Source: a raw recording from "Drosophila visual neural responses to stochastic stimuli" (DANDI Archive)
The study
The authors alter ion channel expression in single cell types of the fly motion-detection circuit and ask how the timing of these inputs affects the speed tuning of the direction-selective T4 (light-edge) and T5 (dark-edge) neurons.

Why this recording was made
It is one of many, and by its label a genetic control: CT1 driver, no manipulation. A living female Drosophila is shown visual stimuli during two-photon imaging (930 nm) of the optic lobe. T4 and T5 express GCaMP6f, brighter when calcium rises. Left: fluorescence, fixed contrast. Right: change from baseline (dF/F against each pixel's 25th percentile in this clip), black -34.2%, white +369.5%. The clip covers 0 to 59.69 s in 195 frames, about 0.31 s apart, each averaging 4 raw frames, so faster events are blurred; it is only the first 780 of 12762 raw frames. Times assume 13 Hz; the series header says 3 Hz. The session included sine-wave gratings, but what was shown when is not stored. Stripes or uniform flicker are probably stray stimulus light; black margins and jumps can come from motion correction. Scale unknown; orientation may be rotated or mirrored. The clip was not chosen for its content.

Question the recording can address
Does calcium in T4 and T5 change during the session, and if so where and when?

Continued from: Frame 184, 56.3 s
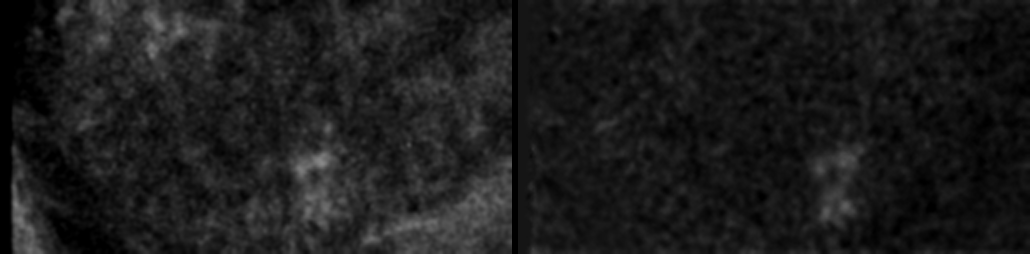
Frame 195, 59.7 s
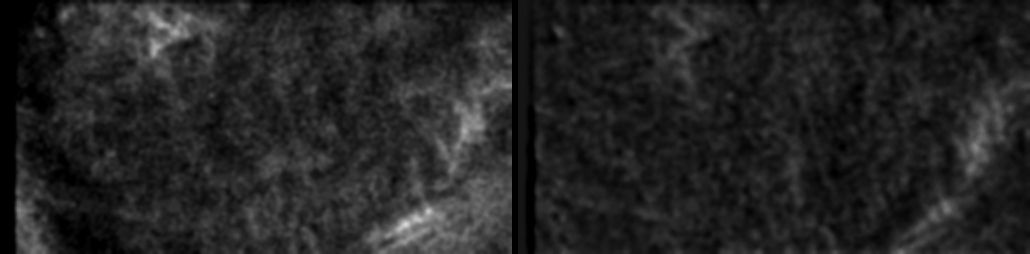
The small T4/T5 group falls silent without launching a sweep, and another set of processes beside the dense band becomes active as the clip ends. The two-lobed cluster keeps only one lobe by 56.9 s and is nearly gone by 57.5 s. It fades in place, so my suggestion that it opened a fifth travelling cycle is not supported; its drive was probably weak or brief.

After a short quiet spell, a faint curved line of neurites appears at 58.5 s. By 58.8-59.1 s it is stronger and a second group faces it, so the two outline a loop very like the one at 9.8 s; by 59.7 s the line broadens and the group across the neuropil rises modestly. Other control flies also become active within the last 2-3 s, and the background light begins to rise. The same visual stimulus that preceded the first sweep is probably returning, about 49 s later. The band's margin sharpens into bright strands, so a focal shift probably contributes there and perhaps to the neighbouring neurites' shape.

No travel is visible before the clip ends, so whether a fifth sweep follows cannot be told.

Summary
T4 and T5 compare differently delayed inputs from neighbouring points in visual space; moving light edges (T4) or dark edges (T5) should therefore excite the map in sequence, raising calcium and GCaMP6f fluorescence. Here, a small patch active at 0 s faded within a second. Travelling sweeps then crossed the neuropil at about 11.1-13.5, 23.4-25.8, 33.2-36.0 and 45.8-48.6 s, each crossing most of the view in just over 2 s. The first two moved toward and along the dense band, the last two the opposite way on a neighbouring inner strip. Each position usually cleared within a frame or two, consistent with brief excitation followed by calcium removal. Four other control flies show sweeps at the same times with the same reversal, so a shared moving stimulus drove them. A faint background light rose around the first and third sweeps and fell around the second and fourth, so these were probably light and dark edges. Other groups stayed active in place for seconds, mostly while the light was raised. The network was nearly silent at 2-8, 26.5-32.6 and 52-55 s, when the screen was probably dark. At the end, a loop like that at 9.8 s returned.

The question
The movie answers it well for where and when. Calcium changes in the labelled T4/T5 population: strong groups rise and fall within a few frames while nearby tissue holds its place. The best evidence is the four sweeps. The two strips used by opposite directions are probably adjacent lobula plate layers, since T4/T5 cells with opposite preferences end in neighbouring layers (PMC7069908). T4 is the likelier source of the first and third sweeps, T5 of the second and fourth, but this rests on stray light and not on a stimulus record. A far-side corner and strand flared only with the first and third sweeps, which fits brightening-sensitive neurites. Focal shifts weaken evidence from the dense band's strands, especially at 49.5-49.8 and 59.7 s. The absolute times depend on the assumed 13 Hz. A single control clip cannot show how channel expression affects speed tuning.

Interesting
1. Opposite sweep directions use neighbouring strips: the first two share one route, the last two another, and two other control flies clearly show the same separation. Adjacent layers with opposite preferences explain this best. I am fairly confident of the separation, moderately of the layer identity. Labelling the layers, or one T4/T5 subtype, would test it.

2. Some neurites beside the band stay active for seconds (13.5-17.5 and 35.1-38.5 s), while sweep sites clear quickly; the second sweep leaves no such activity. The background light was raised after the first and third sweeps but low after the second, so steady light may help sustain them. However, one control fly with the same sweeps lacks such groups. Repeated drive, weaker inhibition or the fly's state could also contribute. I am confident of the difference, but not of its cause. Brief local stimuli on bright and dark screens would separate these; locally blocking GABA receptors would test inhibition.

3. A bent patch active at 47.7 s reappears more weakly at 49.2 s in nearly the same shape, without its neighbours following in sequence. The same cells may have been reactivated locally, or brought back into focus. Confidence is low because focus shifted soon afterward. Repeating the stimulus would show whether the second rise recurs; a static co-expressed red marker would control for focus.

